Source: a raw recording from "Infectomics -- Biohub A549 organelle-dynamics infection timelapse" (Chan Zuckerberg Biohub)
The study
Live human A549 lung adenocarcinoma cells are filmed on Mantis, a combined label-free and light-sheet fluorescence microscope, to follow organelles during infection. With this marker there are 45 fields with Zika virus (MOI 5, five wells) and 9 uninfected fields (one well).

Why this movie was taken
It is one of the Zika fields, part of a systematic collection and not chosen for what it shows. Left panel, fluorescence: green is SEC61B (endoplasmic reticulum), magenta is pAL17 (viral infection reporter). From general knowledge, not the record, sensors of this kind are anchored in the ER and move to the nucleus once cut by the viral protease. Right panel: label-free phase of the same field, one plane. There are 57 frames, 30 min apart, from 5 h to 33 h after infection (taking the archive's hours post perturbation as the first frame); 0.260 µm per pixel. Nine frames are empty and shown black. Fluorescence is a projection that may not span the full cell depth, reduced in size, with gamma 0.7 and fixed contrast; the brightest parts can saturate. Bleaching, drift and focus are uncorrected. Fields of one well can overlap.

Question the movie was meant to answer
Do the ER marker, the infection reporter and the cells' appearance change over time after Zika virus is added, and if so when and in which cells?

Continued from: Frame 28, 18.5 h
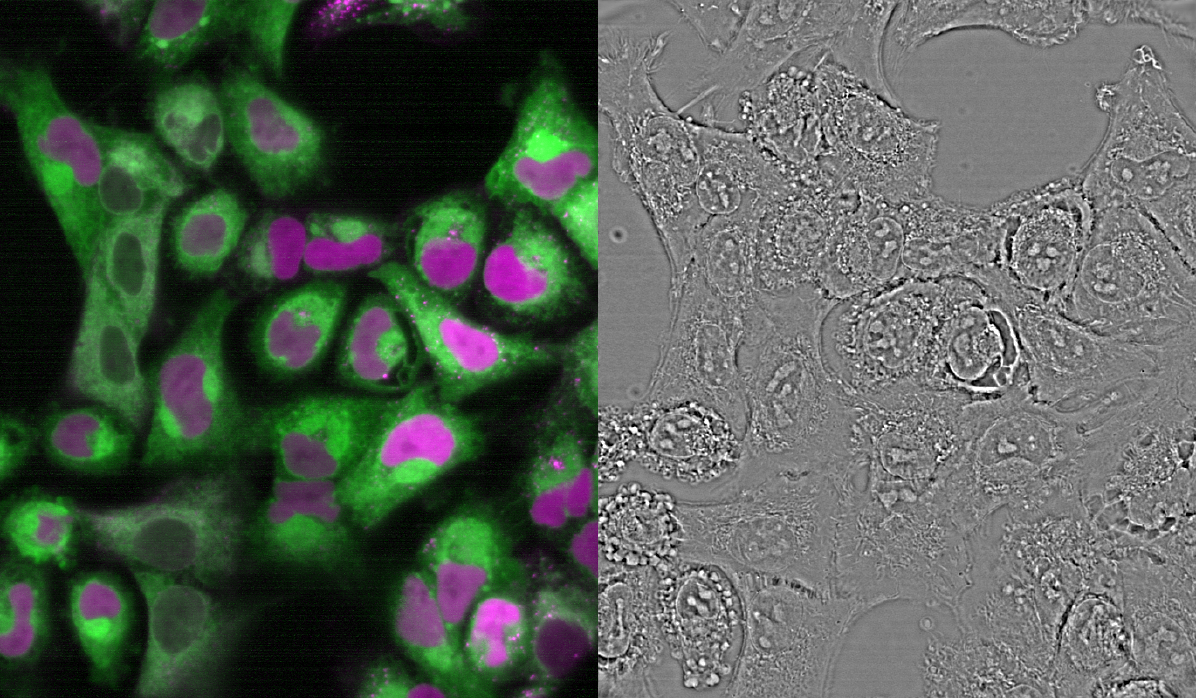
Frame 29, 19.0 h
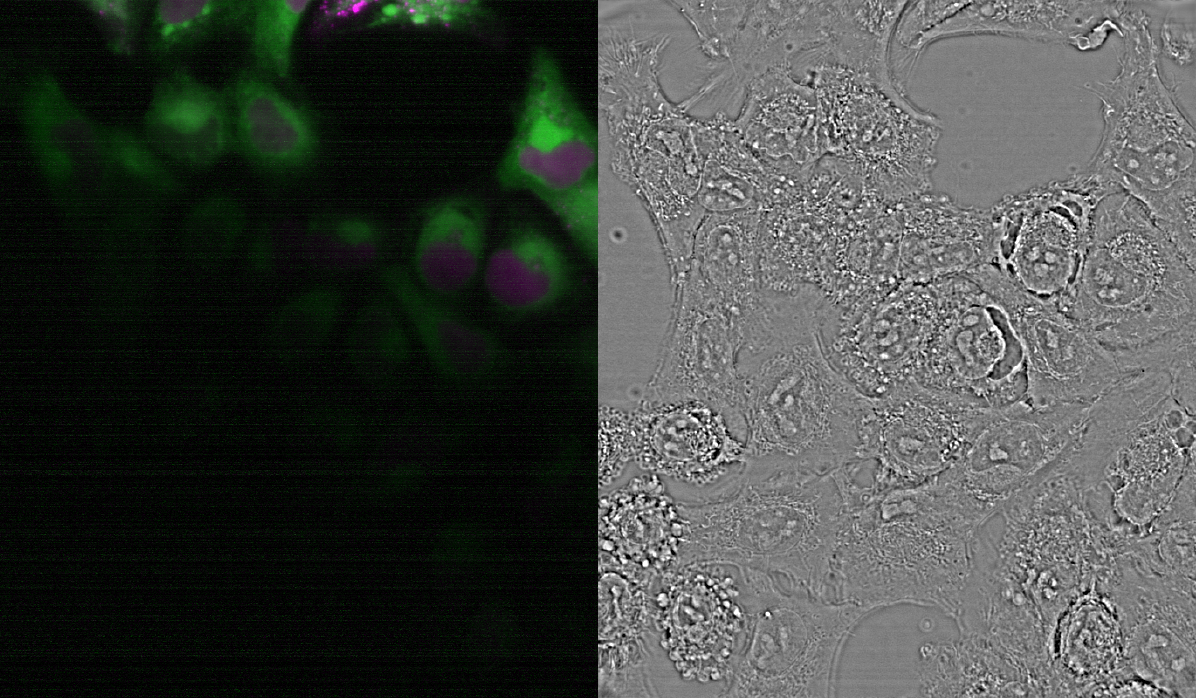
The A549 cells probably did not lose ER or reporter here. Both markers collapse together within 30 min, least in the upper right and almost completely lower down, in infected-looking and reporter-poor cells alike. Phase still shows intact, attached cells with nucleoli, so this is best read as a fluorescence illumination or detection failure, and reporter cleavage cannot be judged at this time.

Phase shows the vacuolated cells progressing. The right central daughter's smooth crescent widens beside its nucleus, and similar clefts are clearer around a cell in the right-hand cluster, consistent with continued swelling, although their membrane origin is still unknown. A lower-left oval cell remains covered in blebs, suggesting sustained cortical contraction or stress, while its neighbour above flattens at one side.

The upper-left daughter with the cleft nucleus looks flatter, with nucleoli visible, so its blebbing was probably slow or stressed respreading after its recent birth.

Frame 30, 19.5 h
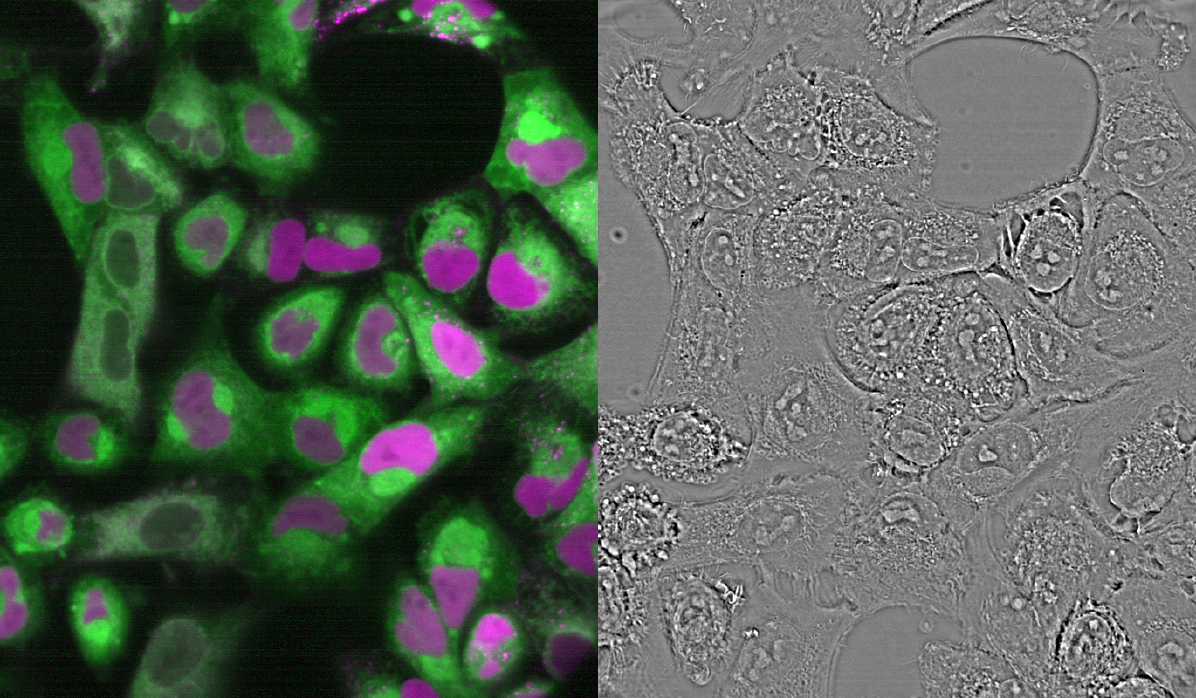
The A549 cells regain both markers at 19.5 h in the same nuclei and ER masses as before, confirming that the 19.0 h loss was an acquisition failure. The two cell states are now clear. In most reporter-filled cells, SEC61B forms a dense juxtanuclear body that dents the nucleus into a kidney or crescent. Reporter-poor cells, such as the left mid-height pair and a broad lower-left cell, keep smooth oval nuclei and a finer ER carrying both markers. This pairing fits uncut reporter still on ER membranes in one group and NS2B-NS3 cleavage with viral remodelling in the other, although expression differences could contribute.

The right central daughter loses its widening phase crescent within 30 min, but keeps its notched nucleus and partly hollow ER mass. Its swelling is therefore reversible, perhaps by emptying or fusion, rather than steadily progressive. The heavily blebbed lower-left cell smooths and retains nuclear reporter, arguing against terminal lysis.

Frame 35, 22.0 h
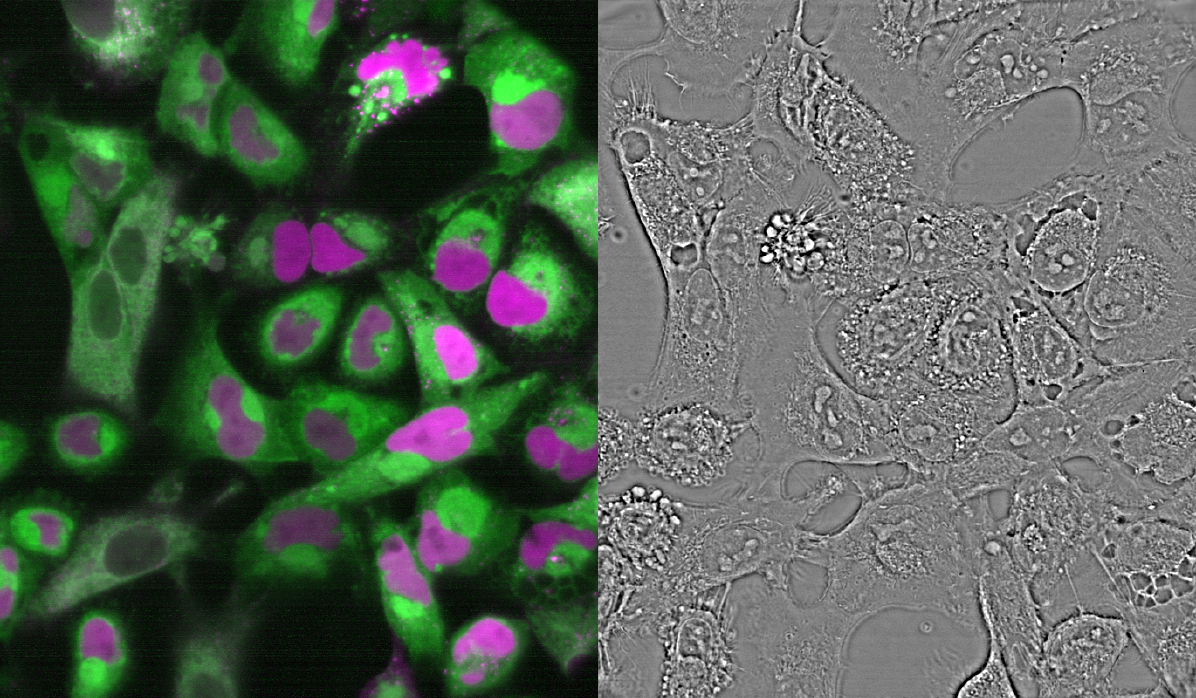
A reporter-filled cell beside the central-upper pair dies, the clearest death so far. It is one of the daughters born at 11.5 h and stays intact with a filled nucleus through 21.0 h, but by 21.5 h it is a shrunken cluster of refractile blebs. By 22.0 h SEC61B is in separate globules and the nuclear reporter is almost gone. Its sister, also filled, remains spread. Such rapid collapse into blebs suggests apoptosis, probably virus-induced; without a caspase or membrane-integrity marker, the route is unproven.

Vacuolation also advances. The cell at the lower right edge fills with a honeycomb of phase-smooth spaces, separated by thin SEC61B strands, by 21.5–22.0 h, and an upper-left cell gains a large SEC61B-poor vacuole. Swollen ER is possible, but displaced cytoplasm would look similar.

The sisters born upper-left at 17.0 h now change. The cleft-nucleus one gains nuclear reporter, and its nucleus lies in lobes around a round SEC61B body. In the other, SEC61B condenses beside the nucleus by 20.5–21.0 h, while nuclear reporter has barely begun to rise, so visible ER gathering can come before clear nuclear reporter. The left mid-height pair remains poor. A strongly filled upper cell carries SEC61B in round globules yet moves into the gap, so severe ER disruption does not immediately abolish motility.

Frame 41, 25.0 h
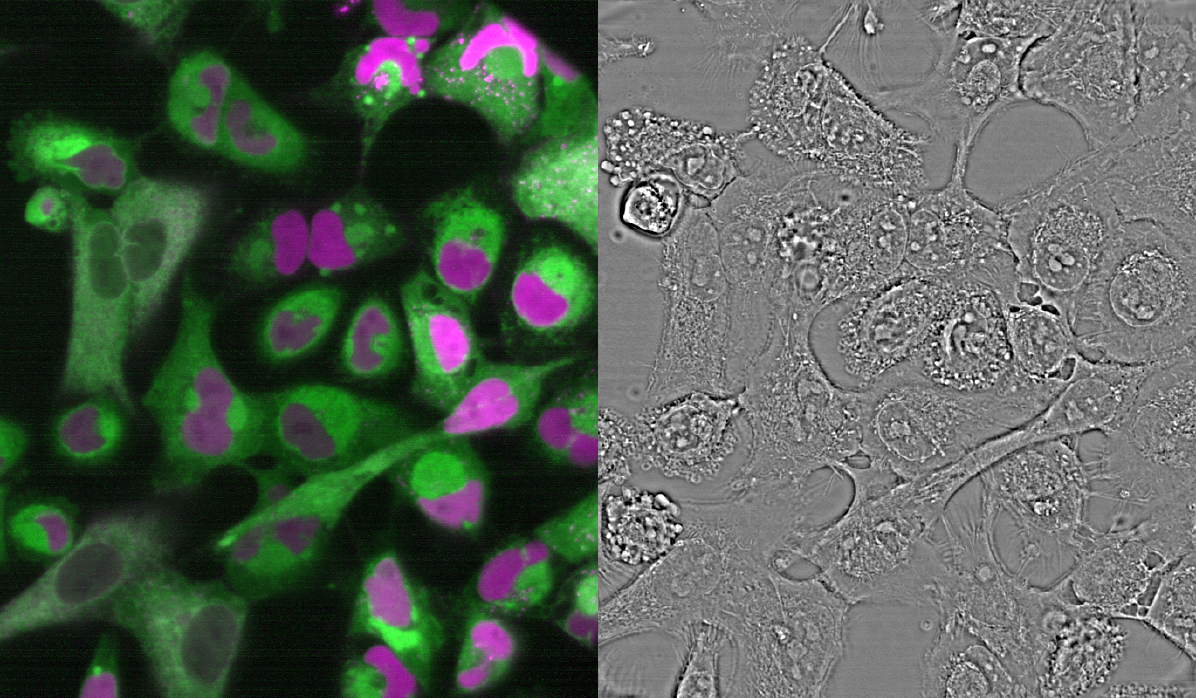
Infected-looking cells now separate into those that die and those that survive with a remodelled ER. The upper-left vacuolated cell blebs violently by 22.5 h and by 24.0 h is a compact, highly refractile remnant holding little of either marker, a second probable apoptosis. Its neighbour persists with a dense SEC61B mass and a reporter-filled nucleus. The earlier corpse loses its remaining SEC61B by about 24.0 h while phase debris persists, suggesting leakage or degradation of its contents.

The juxtanuclear ER is not uniformly stable. Below the right-hand cluster, one mass rounds into a large globe and presses its nucleus into a cap by 23.5 h, yet in the adjacent elongated cell the dense body spreads along a narrowing process, so cell stretching can reshape it. The honeycombed lower-right cell loses most of its vacuolated periphery without dying, while small SEC61B-poor vacuoles persist in a cluster cell.

The left mid-height pair stays reporter-poor with smooth nuclei, as does a cell spreading in from the lower edge, so even at 25 h cleavage is not universal.

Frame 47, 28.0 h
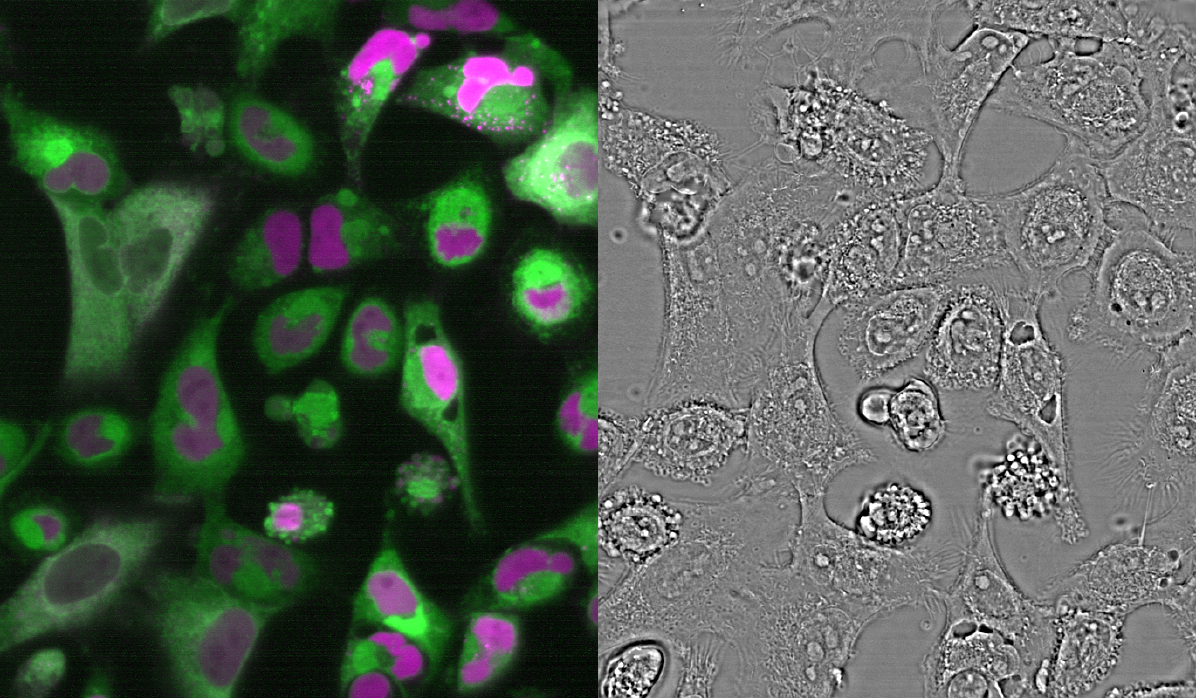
Death now spreads through the infected-looking cells, with four collapsing within about an hour. The cell below the central daughters blebs by 26.0 h, the neighbour with the globular ER mass and the body of the elongated cell by 26.5 h, and the cleft-nucleus upper-left cell rounds at 26.5 h and blebs by 27.0 h. Each goes from attached to a cluster of blebs within roughly 30–60 min, fitting apoptosis. The elongated cell's nucleus was full by 11 h but the cleft one only began filling near 21 h, so these deaths do not follow a fixed delay after cleavage; signals from dying neighbours could contribute. Nuclear reporter strength does not predict death either: the first of the four had a dim nucleus, while the elongated cell's equally bright former neighbour survives with growing SEC61B-poor vacuoles. The sisters of the globular-ER and cleft-nucleus cells also survive.

Nuclear reporter is also lost differently. The globular-ER cell scatters it into blebs, whereas the elongated cell keeps a compact remnant at 28.0 h, probably in condensed nuclear material.

Two right-hand cells shrink around enlarged ER masses, and the rightmost nucleus looks smaller where dense SEC61B presses on and overlies it. One broad lower-left cell gains nuclear reporter, suggesting late cleavage; its neighbour and the left mid-height pair remain poor.

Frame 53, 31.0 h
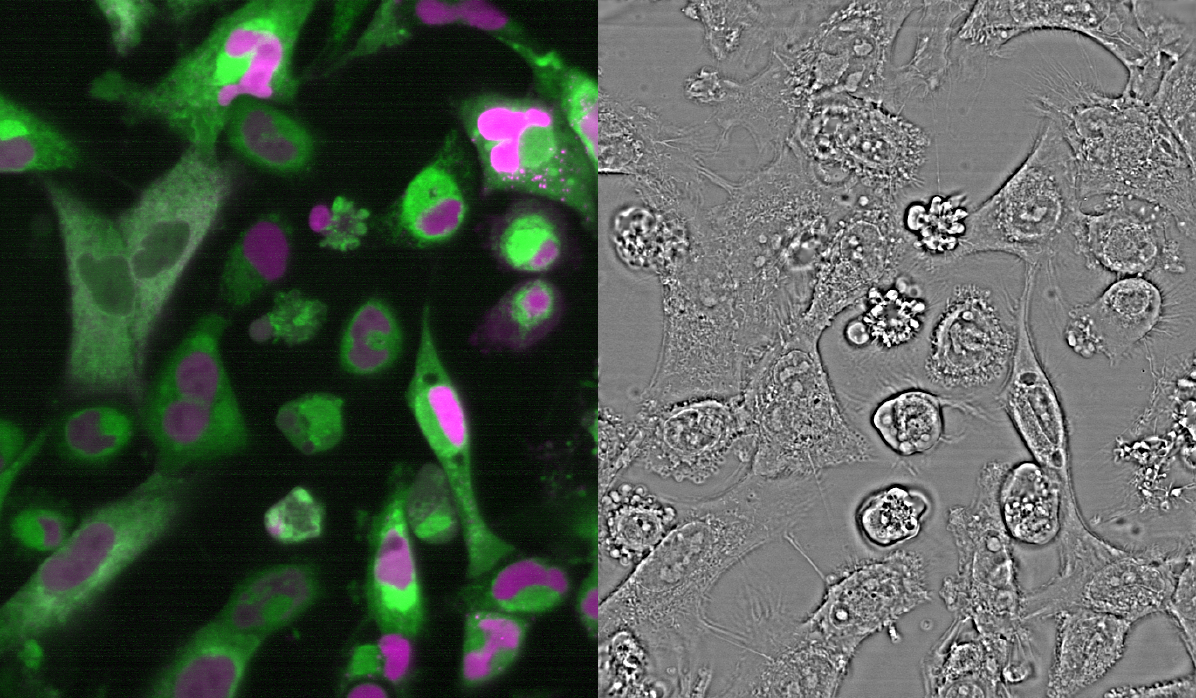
Even an infected-looking A549 cell with a dense ER mass can still divide. The rightmost such cell rounds smoothly by 29.5 h as reporter floods its cytoplasm, consistent with envelope breakdown. Two daughters appear by 30.5 h, and both nuclei regain reporter by 31.0 h, probably by re-import. The SEC61B mass stays compact through mitosis and passes mostly to the upper daughter, so division probably shares the remodelled ER unequally.

Death continues among reporter-filled cells. The left central daughter, born near 8 h, rounds at 29.0 h and blebs by 29.5 h, while its sister stays spread with its notched nucleus intact, so even sisters with similar ER masses die at different times. A right-edge cell collapses by 30.0 h. One of the SEC61B-poor central-upper pair goes from spread to blebs between 30.0 and 30.5 h, its reporter ending in a separate body, while its partner is still attached.

The broad lower-left neighbour gradually gains nuclear reporter, consistent with late cleavage, while the left mid-height pair remains poor.

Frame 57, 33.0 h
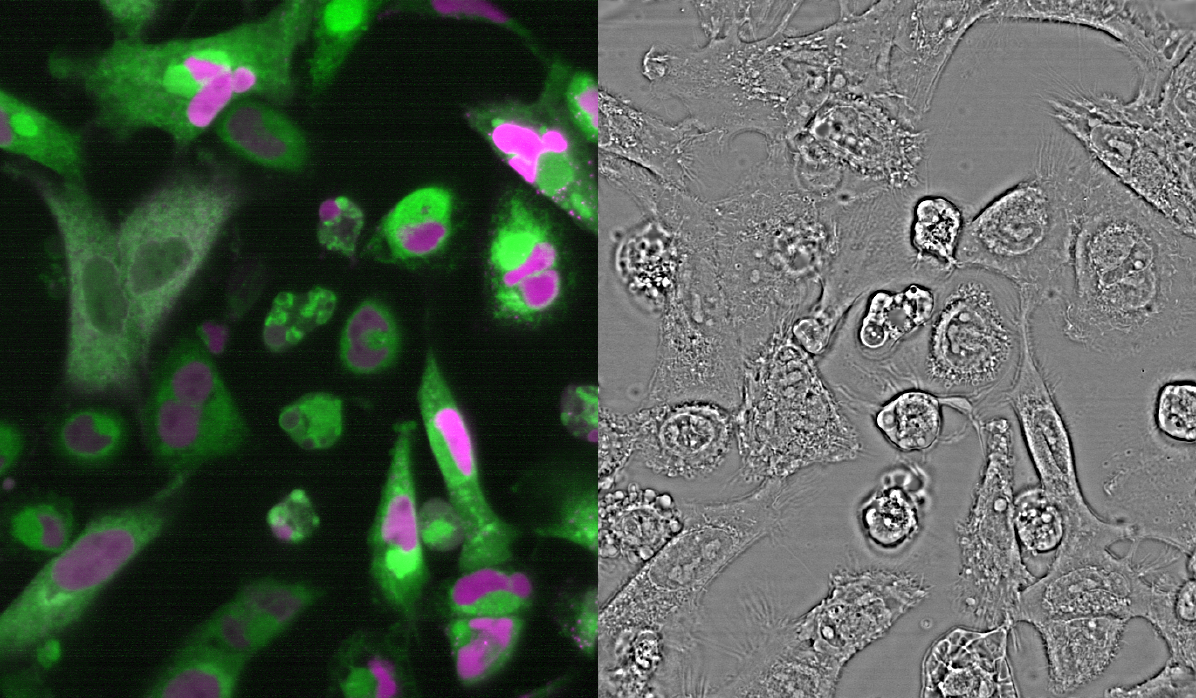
The A549 cells end the movie in divergent states, and one more reporter-filled cell is lost, in an unusual way. The survivor of the central-upper pair keeps a full nucleus through 32.5 h. By 33.0 h only a faint ghost and a small reporter-positive body with a trace of SEC61B remain, and phase shows open substrate where the cell lay. Such abrupt loss without a blebbed remnant could be membrane rupture, or detachment and fragmentation between frames; a single last time point cannot separate them. The older corpses merge their many blebs into a few rounded, SEC61B-lined compartments.

The right-hand daughters clear cytoplasmic reporter as their nuclei enlarge, strengthening re-import. They then press together, with no clear boundary in phase by 33.0 h, so cytokinesis may have failed and left one binucleate cell; tight contact is the alternative. A bottom-edge cell now swells into a coarse honeycomb.

The left mid-height pair, born at 16.0 h, stays reporter-poor with smooth, unindented nuclei beside no dense ER mass at 33 h, whereas the broad lower-left cell is now clearly filled. Cleavage, ER remodelling and death therefore remain cell-specific, although infection was not measured independently.

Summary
The A549 cells begin with SEC61B in a reticular ER and, in most cells, little nuclear reporter, although about half a dozen nuclei are already filled at 5 h. Zika builds its replication sites from ER membranes, and its protease should free the reporter to enter the nucleus. Nuclear reporter nearly doubles in a right-hand pair and a lower-left nucleus between 8.5 and 11 h, and rises in an upper-left and a top cell. More cells follow by 14.5 h, with late additions up to 33 h. From about 10.5–12.5 h in some cells and more widely after 13.5 h, SEC61B gathers into dense juxtanuclear masses that notch nuclei, probably viral remodelling. Some cells vacuolate from about 15 h. Roughly ten infected-looking cells are lost: one by 21.5 h, one at 22.5–24 h, four at 26–27 h, three at 29.5–30.5 h and one at 33 h, mostly by blebbing collapse that resembles apoptosis. Blebbing alone is not death: one lower-left daughter blebs from 10.5 h for most of the movie. Division continues throughout, even in some reporter-filled cells. The left mid-height pair born at 16 h keeps finer ER and little nuclear reporter to the end.

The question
Largely yes. All three readouts change: nuclear reporter (mainly 8.5–14.5 h), ER masses (10.5–19.5 h, overlapping it) and blebbing death (21.5–33 h). Death comes last, but reporter and ER have no fixed order: an upper-left daughter packs its ER by 20.5–21 h, before its nucleus clearly fills. The changes fall mainly in the same cells, and 19.5 h and 33 h show the contrast with smooth, reporter-poor ones. Two uninfected fields also hold filled nuclei at 5 h, so a filled nucleus alone does not show infection. Their nuclei do not brighten, however; they fade to about half or less by 33 h, no comparable dense ER masses or spreading death are seen, and the cells grow towards confluence. Here the brightest nuclei gain, while typical reporter relative to SEC61B across the cells falls from about 0.66 to 0.30, against 0.64 to 0.63 and 0.60 to 0.42 in the uninfected fields, as expected if reporter leaves ER membranes. A Zika field from another well shows the same nuclear rise from about 8.5–10 h. In other work a related dengue reporter began moving at about 8 h (PMC9640912), and Zika concentrated ER near the nucleus from about 16 h (PMC10754076). Limits remain: infection was not measured independently, both uninfected fields come from one well, mitosis redistributes reporter, and bleaching is uncorrected. Marker loss at 19.0 h was an acquisition failure.

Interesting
First, a cell with a dense ER mass divides at 29.5–31 h; the mass stays compact and goes mostly to one daughter. Remodelled ER, perhaps with replication sites, may be inherited unequally. The division is clear, the viral content unknown. Staining for dsRNA or NS3 after tracked divisions would test it; a membrane marker would show whether cytokinesis then failed.

Second, sisters meet different fates. In four pairs born during the movie (8, 11.5, 12 and 17 h), one sister blebs to death and the other is still attached at 33 h. Nuclear reporter strength does not predict which cells die: a dim cell dies at 26 h and one of the two brightest neighbours survives. Unequal viral load, ER stress or innate signalling could decide; in A549 cells RIG-I signalling protects against Zika-induced death (PMC7349056). Confidence is moderate, from few cells. Caspase, ER-stress and interferon reporters in tracked sisters would test it.

Third, vacuolation can reverse: the left central daughter's crescent closes by 18.5 h, its sister's by 19.5 h, and a honeycombed cell loses most of its vacuoles by 25 h without dying. The reversal is fairly secure, the vacuoles' origin is not. Luminal-ER, macropinosome and lysosome markers, or correlative electron microscopy, would identify them.

